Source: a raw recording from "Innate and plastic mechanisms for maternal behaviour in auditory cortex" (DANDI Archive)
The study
Pups away from the nest emit ultrasonic distress calls, and virgin females can learn to retrieve them while co-housed with a mother and litter. The authors imaged calcium in excitatory or inhibitory neurons of female auditory cortex during tones, recorded pup calls and morphed calls, to ask how much sensitivity to calls is innate and how experience and oxytocin shape it.

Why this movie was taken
It is one of many recordings made to measure cell responses to different sounds. It shows the left auditory cortex in vivo of mouse EV38 (C57BL/6), a pup-experienced, co-housed virgin. The single grey panel shows a calcium indicator (type not recorded) in excitatory neurons; cells brighten as calcium rises with firing. Pup calls morphed in tempo (changed inter-syllable interval) were played, but sound times are not stored. The session label includes 71b, listed as a prototypical call. Imaging was at 3.9 frames/s; the 59.14 s excerpt comes from raw frames 1701-1934 of 2020, with a 3-frame (0.8 s) running mean, slight smoothing and fixed contrast. Motion and bleaching are uncorrected, so image shifts or focus changes would remain. Scale unknown; the view may be rotated or mirrored. The clip was not chosen for its content and may be uneventful.

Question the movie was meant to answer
Which excitatory neurons, if any, change brightness while tempo-morphed pup calls are played, and when?

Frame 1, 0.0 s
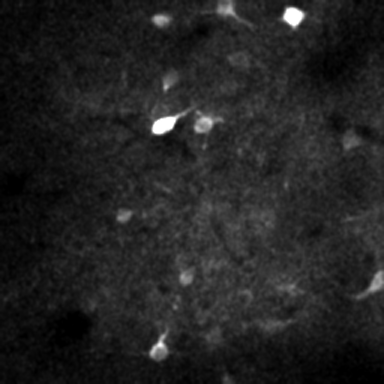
Excitatory neurons of the left auditory cortex sit here among a dim felt of dendrites and axons, the neuropil, in a co-housed virgin that has lived with pups. Sound reaches such cells through thalamic and local cortical synapses. When a cell fires, calcium enters through voltage-gated channels and binds the indicator, and the soma brightens and then fades over roughly a second as calcium is pumped out. Local inhibition normally keeps this firing sparse. The experiment asks which cells respond to pup calls whose syllable spacing has been altered, and so how widely tuned they are to call tempo.

At this moment about a dozen somata stand out, several with a proximal dendrite in the plane. The neuron beside the brightest central cell and the one at the lower edge show a ring with a dimmer centre, as expected when indicator stays in the cytoplasm and out of the nucleus. Two somata are filled to saturation, with no visible nucleus. They may be firing, but heavy expression or indicator in the nucleus of an unhealthy cell is equally possible, and clipping could hide further rises. Dark gaps are probably blood vessels. One frame gives only a baseline, so activity must be judged from change.

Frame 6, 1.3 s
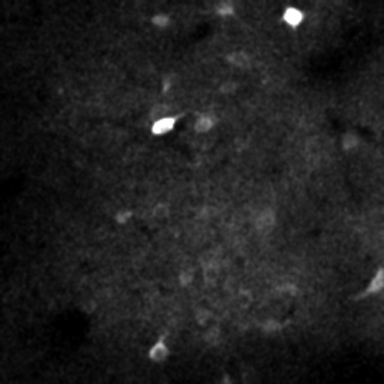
Many excitatory neurons are clearing calcium together, as if the excerpt opened just after they had fired. Within about 1.3 s the lower-edge neuron, the ringed neighbour, the left-hand soma of the upper border, the dendrite-bearing neuron beside it and two small somata at mid-left and lower centre all dim by roughly a fifth to a third. Each dims in place with its outline kept, and thin proximal dendrites fade first. Calcium extrusion and re-uptake would do this. Dendrites, with more membrane for their volume, usually clear sooner than somata.

The tissue itself barely moves, and faint ringed neurons that did not take part, such as the one touching the brightest central cell, hold their brightness. They look clearer only because their neighbours are fading. A loss of focus or a change of depth would have dimmed these quiet cells as well. The brightest central cell and the upper-edge neuron stay near clipping, so any fall in them is largely hidden, and the right-edge neuron stays bright. No neuron shows a new calcium rise yet.

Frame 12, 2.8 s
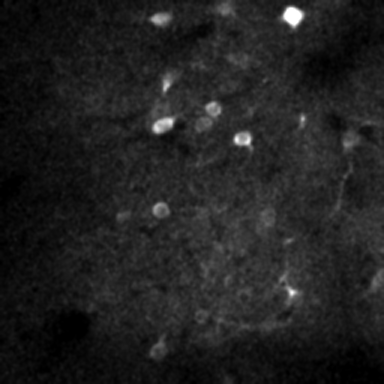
A second group of excitatory neurons now fires within about a second. The mid-left ringed soma leads, brightening by 2.0 s. Between 2.0 and 2.8 s it is joined by the upper cell touching the original ringed neighbour, the ringed cell farther right, the neuron above the brightest central cell and the left-hand soma of the upper border. Several rise two- to four-fold around dark, indicator-poor nuclei. Spike-driven calcium entry explains such fast, separate rises in place.

A branched, bright-tipped structure with a curved process at lower right, and a thin dendrite below the far-right soma, light up in the same second. They are probably dendrites of cells whose bodies lie off-plane, filled by backpropagating spikes or synaptic input. Meanwhile the first group keeps clearing: the lower-edge and right-edge neurons and the brightest central cell dim, and the last regains a dimmer centre, so its filled look was partly clipping.

The tissue hardly moves, so this is a change of active cells, not of depth. Shared input, from sound or from ongoing cortical activity, could recruit them. Chance overlap is also possible, and without sound times none can be called a call response.

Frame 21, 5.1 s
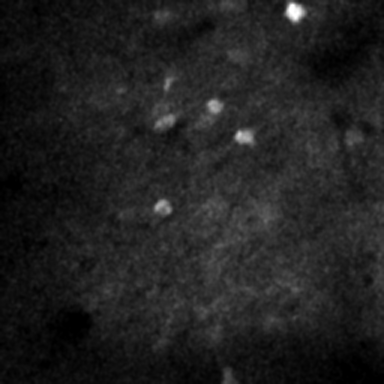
The neurons that fired near 2-3 s peak and begin clearing calcium, each on its own schedule. The left-hand soma of the upper border and the neuron above the left-hand pair are highest near 3 s. The central pair's upper cell and the ringed cell to its right climb until about 3.8 s, filling their dim centres as they near clipping, and the mid-left soma has a further rise near 4.6 s. Such staggered peaks fit separate spike trains, not a common movement. The upper cell's partner and the quiet upper cell of the left-hand pair hardly change.

The lower-right branched structure and the dendrite below the far-right soma fade within about a second, faster than most somata, as expected of thin processes. The lower cell of the left-hand pair and the lower-edge neuron keep fading from earlier.

From about 4.4 s the cortex really does slide, by about a quarter of a soma diameter, and fine outlines soften. Some change of depth may go with it, so late loss of detail is partly movement. The somatic rises came before it.

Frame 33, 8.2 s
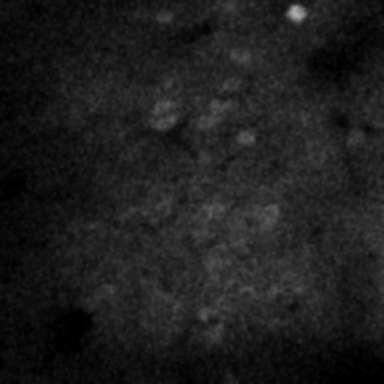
The neurons that fired near 3-4 s return towards rest. The ringed cell to the right of the central pair, the pair's upper cell and the mid-left soma decay smoothly in their own outlines, the mid-left cell reopening into a faint ring. Calcium extrusion and re-uptake, slowed by release from the indicator, would give this course over several seconds. The upper-edge neuron drops below clipping, so its brightness too reflects changing calcium and is not fixed by expression.

Near 5.9 s a different event passes through the felt between the cells: the neuropil over the middle of the field brightens slightly, and two bright dots above the left-hand pair flash and are gone about a second later. Many small dendrites or axons taking up calcium together would do this. The dots are probably neurites cut across.

The cortex is displaced sideways and wavering during this period, so faint outlines blur and a depth contribution to the last dimming cannot be excluded. No soma rises in isolation, and nothing can be tied to a call.

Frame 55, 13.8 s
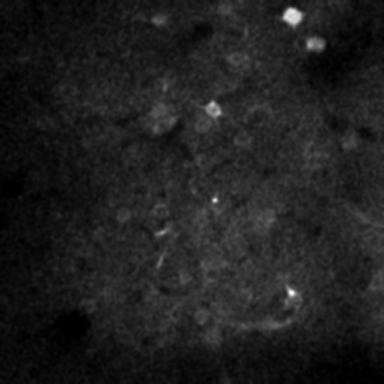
After a quiet few seconds, several excitatory neurons fire one after another. The left-hand soma of the upper border roughly doubles between 8.2 and 10 s and stays up until about 12 s. The soma beside the upper-edge neuron, almost invisible before, lights up at 11.8 s and is half cleared within 2 s. The upper-edge neuron follows, climbing back towards clipping by 12.8 s. The central pair's upper cell rises last, from about 13.3 s, around a dim nucleus while its partner stays dim.

Fast rises and slower falls in fixed outlines are what spike-driven calcium entry and later clearance produce. Since these neurons take turns, no single movement of the cortex explains them.

By 13.8 s short neurites at mid-left and, at lower right, a bright spot with a curved process also light up. The lower-right shape matches the one seen near 3 s, so probably the same dendrites are active again, perhaps belonging to an off-plane cell. Quiet ringed cells keep their brightness meanwhile. Without sound times none of these events can be tied to a call.

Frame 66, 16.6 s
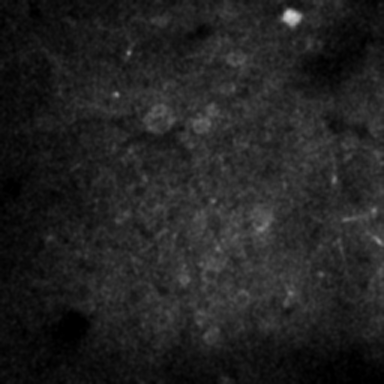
The central pair's upper cell clears its calcium, falling halfway within about a second of its plateau at 13.8-14.3 s while its outline stays put and its partner hardly changes. Extrusion and re-uptake after a short burst would produce this. The mid-left ringed soma gives a small, brief rise at 14.6 s, and the right-edge neuron doubles at the same time and then decays more slowly. The upper-edge neuron has another, smaller peak near 15.9 s on top of its earlier one. These are separate calcium transients. The mid-left neurites and the lower-right spot and curved process fade over the same seconds, as dendrites of briefly active cells would.

From 16.1 s the event seen near 5.9 s returns: the two dots above the left-hand pair flash in the same places, and the neuropil brightens again, about 10.5 s later. Thin processes near the right edge light up with it. Recurrence in fixed spots points to calcium in particular neurites, probably driven by a shared input, more than to new structures drifting into view. Whether that input is sound cannot be said.

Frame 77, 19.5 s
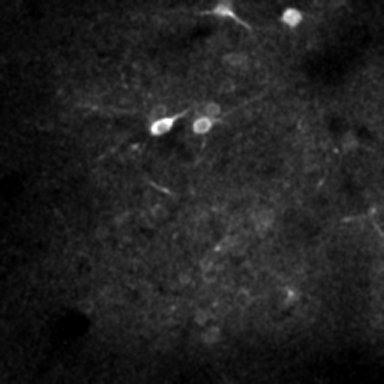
Several excitatory neurons fire almost together at about 19.2-19.5 s. The lower cells of the left-hand and central pairs jump from faint outlines to bright rings within about half a second, while the upper cells touching them barely change. Processes leaving the left-hand cell and others nearby light up too, as expected if backpropagating spikes open dendritic calcium channels. The upper-edge neuron rises again over the same second.

The upper-border neuron with two dendrites starts earlier, from about 18 s, and climbs steadily through 19.5 s, so its calcium is building up; it was lit in this same place, and fading, at the start. A dot at lower centre flashes near 18.4 s, probably a neurite, and the lower-right spot brightens slightly. The recurring dots above the left-hand pair have faded, ending that neuropil event.

The tissue shifts only slightly, near 17.5 s, before these rises. The left-hand cell is the early brightest central cell and the central one the original ringed neighbour: both were clearing at the start and have now fired again. Shared input, sensory or spontaneous, could link them, but coincidence is possible and no call can be assigned.

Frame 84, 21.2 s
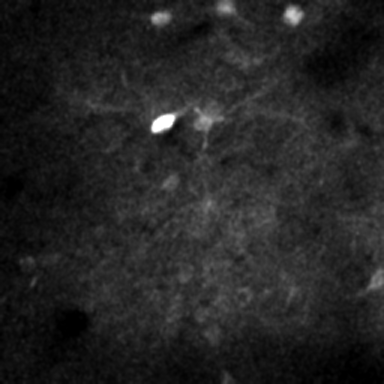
Activity spreads through more of the field. The left-hand pair's lower cell keeps filling until it clips, hiding its nucleus, as continued firing would do. The left-hand soma of the upper border rises about four-fold at 20.2 s, its peak lasting barely a second, as its dendrite-bearing neighbour passes its own peak and starts to fade. The lone soma below the left-hand pair and the right-edge neuron begin to rise by 21.0 s. The neuropil itself brightens from about 20.5 s, so many small processes probably take up calcium along with these somata.

The central pair's lower cell dims and loses its ring after 19.7 s, and from 20.7 s dendrites radiate from the same place. These may be its own dendrites or those of another neuron lying just above or below it. The cortex also begins to slide sideways at this time, so a change of section may help expose them.

The upper cells of both pairs stay near their resting level. The broad rise suggests widely shared input, from sound or from ongoing cortical activity, but no call can be assigned.

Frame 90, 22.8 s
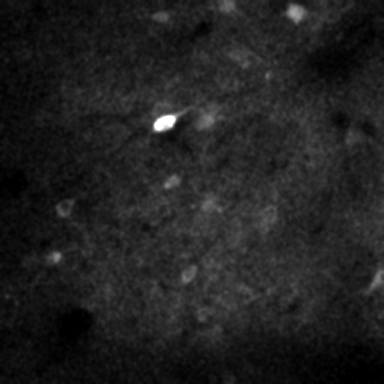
The neurons recruited in this wide event peak and start to clear. The lone soma below the left-hand pair has a clean transient: it roughly triples, peaks at 22.0 s and is halfway down about a second later, in place. The right-edge neuron peaks and fades beside it in time. The oval lower-centre soma rises until about 22.5 s around its dark nucleus. From 22.3 s a ringed soma and a compact one below it light up at the far left. The neuropil brightening, which tops out near 21.5 s, falls back, as it would if many fine processes were clearing calcium together.

The radiating dendrites at the central pair fade to a diffuse glow by about 22 s. The cortex has just slid by about a quarter of a soma diameter, so this loss, and the arrival of the far-left cells, may be partly movement. The staggered somatic rises are not easily explained that way.

The left-hand pair's lower cell stays near clipping, so its continued firing and early decay cannot be told apart. No call response can be assigned.

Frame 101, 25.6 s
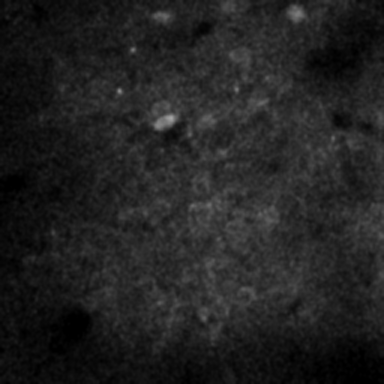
The left-hand pair's lower neuron is clearing calcium after a sustained burst. It leaves clipping by about 23.8 s, regains a dimmer centre and loses its bright ascending process, reaching half its peak more than 3 s after its highest point. It keeps its outline, and the upper cell touching it stays at the same brightness. Extrusion and re-uptake, slowed by the indicator after prolonged firing, would give this course; a change of depth would have altered both cells. The lone soma, the oval lower-centre soma and the far-left pair also fade, consistent with the end of their own transients.

Bright dots above and to the right of the central pair light up from 24.6 s, probably neurites. Near 25.6 s the familiar event returns: the same two dots above the left-hand pair flash and the neuropil brightens, about 9.5 s after the last time and about 20 s after the first. Three repeats at similar spacing suggest that a recurring input drives these processes. A sound repeated at that interval would fit, and so would a slow internal rhythm. The left-hand soma of the upper border rises slightly too. No call can be assigned.

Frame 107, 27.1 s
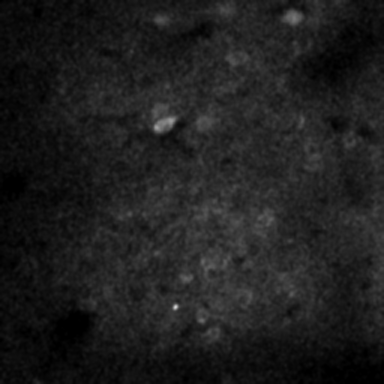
The cortex is briefly quiet, with little somatic firing. The two recurring dots and the neuropil brightening die away by about 27 s, as calcium leaves those fine processes. The left-hand pair's lower neuron stops fading and rises very slightly between 26.4 and 27.1 s, with a bright rim around a dimmer centre. A few more spikes would hold its calcium up in this way while its upper neighbour stays level.

A compact dot at lower centre lights up from 26.6 s in the same place where one flashed near 18.4 s, so it is probably the same neurite taking up calcium again. The oval lower-centre soma begins a modest rise. Fine processes also pass at mid-left and along the probable vessel at upper right.

The tissue drifts back towards its usual position over this interval, so the sharpening of some faint rings at the right and lower centre is probably movement and not activity. No neuron shows a large transient.

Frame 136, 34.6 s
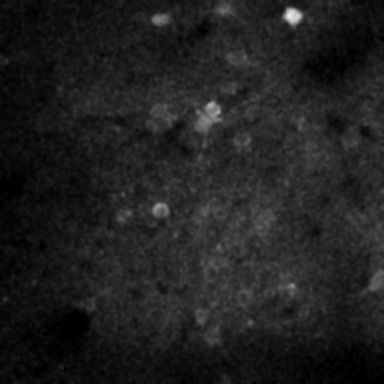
Several excitatory neurons fire in turn. The small mid-left soma goes first, rising about four-fold at 28.7 s and peaking at 29.2 s. The left-hand soma of the upper border follows by 29.4 s and clips near 30.5 s, and the upper-edge neuron by 30.2 s. All decay in place, the first halfway in about 1.5 s and the other two more slowly, as expected of different numbers of spikes followed by calcium extrusion and re-uptake. The lone soma below the left-hand pair gives a small second transient at 28.4 s. The left-hand pair's lower neuron reaches rest.

At the central pair, radiating dendrites brighten near 30.2 s, a clean ring near 33.0 s, and dendrites again by 34.6 s, with the surrounding tissue in nearly the same position. So two neurons probably overlap here, one cut through its soma and one through its dendrites, each firing at its own times.

With the ring, at 33.0 s, a branched structure at lower right and a straight process to its upper left light up, then fade within about a second; they are probably dendrites of an off-plane cell. By 34.6 s the central upper cell and the mid-left ringed soma are firing. No call can be assigned.

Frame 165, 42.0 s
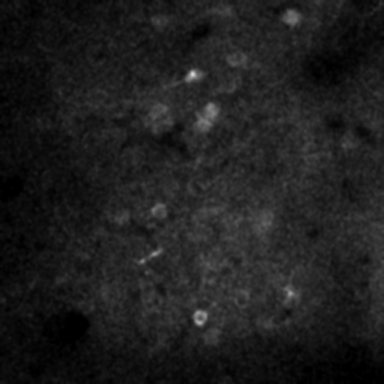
The mid-left ringed soma fires a strong burst, peaking at 35.8 s and half cleared about 2 s later, then a smaller one at 40.7 s. The central pair's upper cell and the dendrites overlying its partner stay bright for several seconds, as repeated firing would keep them. Near 36.5 s the two dots above the left-hand pair flash again in the same places, about 10.5 s after the last time.

At about 38 s the right-edge neuron, the lower-edge neuron and a long lower-right process brighten together and then decay over one to two seconds. The tissue slides a little just then, but it stays displaced until after these signals have faded, so calcium explains them better than passage through the plane. A second lower-right pattern, a bright spot with a curved process, follows at 39.4 s, the shape seen near 3 and 14 s.

The soma with a process above the central pair rises at 41.2 s, a short mid-left neurite from about 41.5 s, and the small lower-centre soma is rising around its dark nucleus at 42.0 s. The upper-edge neuron keeps clearing calcium. No call can be assigned.

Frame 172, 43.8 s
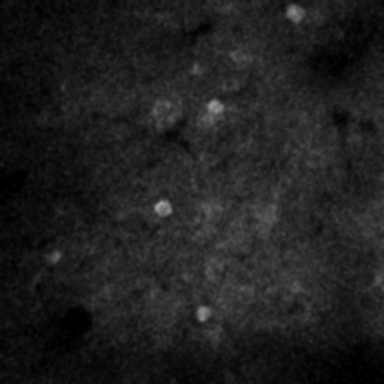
Two excitatory neurons fire within about half a second of each other. The small lower-centre soma completes its rise by 42.5 s, clipping around its dark nucleus, and is half cleared a second later. The mid-left ringed soma more than doubles by 42.5 s and peaks near 43.0 s. It has fired several times already, near 2-5, 14.6, 35.8 and 40.7 s, so it is among the most active cells here. The central pair's upper cell also rises modestly and peaks with it, while the dendrites overlying its partner keep fading. The soma with a process above the pair is clearing.

The rises start in place, before the cortex makes its largest sideways slide, about a third of a soma diameter between 42.7 and 44 s. That slide probably brings the far-left soma into clearer view and removes the mid-left neurite. It may also account for the lower-centre cell losing its dark centre as it dims. Calcium clearance must contribute as well, since both active cells fall while their quiet neighbours keep their brightness. Shared input could link the two cells, but coincidence would also do, and no call can be assigned.

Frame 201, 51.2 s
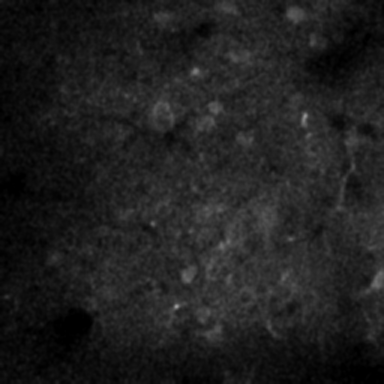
The mid-left and lower-centre neurons return to rest by about 47 s, the mid-left one settling to a crisp, dim ring, as calcium clearance would leave it. Near 46.3 s the two dots above the left-hand pair flash faintly and the neuropil brightens strongly, about 10 s after the previous time. That spacing has now held over five repeats.

Between 47.5 and 49.5 s another set of neurons fires. The central pair's upper cell rises close to clipping by 48.6 s while its partner stays level. The ringed cell to its lower right, a small soma farther right and the soma beside the upper-edge neuron rise with it. A soma with one very bright spot below the centre follows, nearly tripling by 49.2 s, and then the right-edge neuron and the oval lower-centre soma. Most are half cleared within one to two seconds. Focus does improve as the tissue drifts back, but dim rings nearby do not brighten to match, so firing is the better explanation.

By 51.2 s the soma with a process above the pair rises again, and a thin process lights up at the right. Shared input could recruit these cells, but coincidence remains possible and no call can be assigned.

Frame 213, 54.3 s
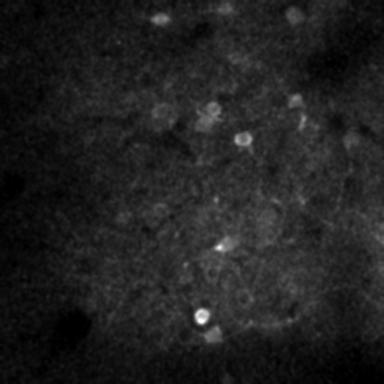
Several excitatory neurons fire in sequence. An angular, pyramidal-looking neuron near the lower edge rises from its resting outline at 51.5 s, peaks by 52.0 s with its ascending dendrite lit, and is half cleared about 1.3 s later. The left-hand soma of the upper border doubles by 52.2 s, one of its many transients in this clip. The small soma touching the angular neuron then forms a bright ring and clips by 53.3 s as its neighbour fades. This is the lower-centre soma that fired near 42.5 s, so it has now fired again. Touching cells that peak in turn cannot be produced by one shift of depth.

Near 53 s the radiating dendrites at the central pair light up again in their earlier pattern. From 53.8 s the ringed cell to the lower right of the pair, the small soma farther right, the soma with the bright spot and, more weakly, the central upper cell rise almost together. These are the cells that rose together near 48.6 s, which suggests that they share an input, though two occasions could still be coincidence. The tissue is nearly still throughout. No call can be assigned.

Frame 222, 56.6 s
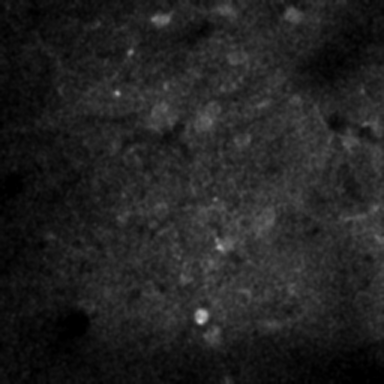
The neurons that rose near 54 s are clearing calcium. The ringed cell to the lower right of the central pair falls halfway in little more than a second and is a faint ring by 56.6 s. The soma with the bright spot peaks at 54.8 s and decays over the next two seconds in place. The small lower-centre soma near the lower edge stays high until about 55.8 s before dimming, so it probably keeps firing for longer. Extrusion and re-uptake in each cell, ending at different times, explain this better than any movement.

Branching neurites right of centre and one near the right edge light up at about 54.5-54.8 s. The finest branches fade first and the right-edge one over another second or two, as dendrites of different calibre would.

From 56.3 s the two dots above the left-hand pair flash once more in the same places, about 10.5 s after the last time, with a raised neuropil. This is the sixth such event at nearly the same spacing. The tissue stays still, so the dots report calcium in recurring neurites, not depth motion. A repeated sound could pace them, but so could a slow internal rhythm.

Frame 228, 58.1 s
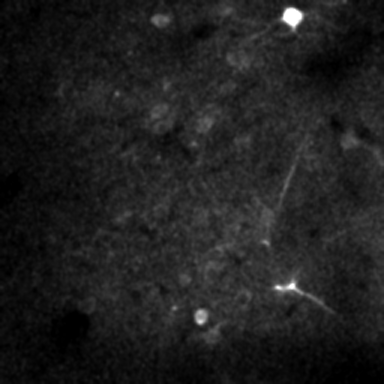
The upper-edge neuron fires again. It starts to rise by about 57.3 s, roughly triples to clipping by 58.1 s, and processes light up beside it. The left-hand pair and the cells around the centre change little and the tissue is nearly still, so spike-driven calcium entry with spread into its dendrites explains this well. Frame averaging may have stretched an abrupt onset.

Over the same steps a branched structure at lower right with a long arm, and a straight process to its upper left, go from barely visible to bright. Their shape closely matches the one that lit up near 33 s, so the same dendrites are probably active again, perhaps those of one off-plane neuron. In pyramidal cells of visual cortex, dendritic calcium signals are largely coupled to the soma [PMC6974354], so firing of a hidden cell body is a reasonable reading.

The small lower-centre soma gives a minor new rise as it clears. The dots above the left-hand pair fade, ending the neuropil event, and the soma with the bright spot returns to rest. Shared input could link the new rises, but no call can be assigned.

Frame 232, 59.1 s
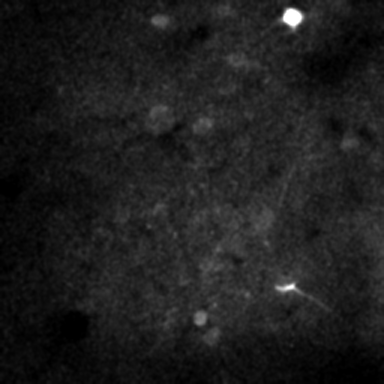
The upper-edge neuron still holds high calcium as the clip ends, while its thin processes fade. Its soma stays clipped in the same place, so continued firing and early decay cannot be told apart. In other neurons thin dendrites clear calcium faster than somata, because they have more membrane for their volume.

The same difference probably shows at lower right: the straight process fades steadily from 58.4 s and the long arm thins, while the thick branch point stays bright until the end. The pattern at 33 s faded in this order too, so clearance from one dendritic tree is the simplest explanation. The tissue drifts only slightly now, and a small depth effect on the finest processes remains possible.

The left-hand soma of the upper border gives a last small rise near 58.6 s, and the mid-left ring brightens faintly at about the same time. The small lower-centre soma keeps dimming in place, consistent with calcium clearance. No call can be assigned.

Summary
Excitatory neurons of auditory cortex integrate thalamic and cortical input. Spikes admit calcium through voltage-gated channels, brightening the indicator until calcium is extruded or taken back up. Here most labelled cells stayed dim while a changing minority fired in brief bursts, typically rising in under a second and falling halfway in one to two. Sparse firing of this kind is known from awake rat auditory cortex, where sounds drive under 5% of neurons strongly at any instant [PMC2214813]. Several cells were already clearing calcium at 0 s, and a second group fired at 2-3 s. Other busy moments came at 19-22 s, 28.5-30.5 s, 34.5-38 s, near 42.5 s, at 47.5-49.5 s and at 51.5-54.5 s, ending with the upper-edge neuron from 57.3 s. Dendrites and other fine processes lit up too, some in the same shape on separate occasions. The cortex also slid sideways by up to about a third of a soma diameter, mainly near 5, 21 and 43.5 s. This changed some faint detail and perhaps the depth slightly, but quiet ringed cells stayed in view at steady brightness throughout, so most large changes are calcium.

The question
The movie answers this partly. It shows which neurons brightened and when, but not whether calls caused it. Clear transients occurred in the central pair's upper cell (3.8, 13.8, from 34.6, 43.0 and 48.6 s), the ringed cell to its right (3.8, 48.6 and 54.3 s), the soma beside the upper-edge neuron (12.3 s), both lower cells of the pairs (19.5 s), the lone soma (22.0 s), the small mid-left soma (29.2 s), the upper-border soma (3, 11, 20.7, 30.5 and 52-54 s), the mid-left ringed soma (2-5, 35.8, 40.7 and 43.0 s), the lower-centre soma (42.5 and 53.3 s), the angular neuron touching it (52.0 s), the soma with the bright spot (49.2 and 54.8 s) and the upper-edge neuron (12.8, 20, 30.7 and 58.1 s, clipped at times). Somatic onsets overlapped no more than independent firing could produce. Without sound times, evoked and spontaneous firing cannot be distinguished and tempo preference cannot be judged.

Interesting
1. Two dots above the left-hand pair, and several other fine processes, flashed with a slight neuropil brightening near 5.9, 16.5, 25.9, 36.5, 46.3 and 57 s, a mean spacing of 10.2 s. They stayed dark at other times even when the tissue lay in the same position. A sound repeated at that interval could pace them, but so could a slow internal rhythm or regular movements of the animal. No comparable group of points appeared in three other recordings, two of them from this mouse. Confidence is high that they recur and low for the cause. Aligning the dots to the sound log, and recording in silence, would test it.

2. Touching neurons behaved independently. The left-hand pair's lower cell rose several-fold at 19.5 s while its upper partner stayed level all through the clip, and the two touching lower-edge cells peaked in turn near 52 and 53.3 s. Neighbours may receive different inputs or inhibition. Confidence is high for the difference and low for its cause. Paired recording would test this.

3. Two different dendritic patterns occupied the lower right: a bright spot with a curved process (3, 14 and 39.4 s) and a branch with a long arm and a straight process (33 and 58 s). Each returned in nearly the same shape, so they are probably dendrites of two off-plane neurons. At the central pair, a ring and a set of radiating dendrites also lit up at different times, as two overlapping cells would. Confidence is moderate. Volumetric imaging with a calcium-insensitive second fluorophore would reveal the parent cells and exclude depth changes.

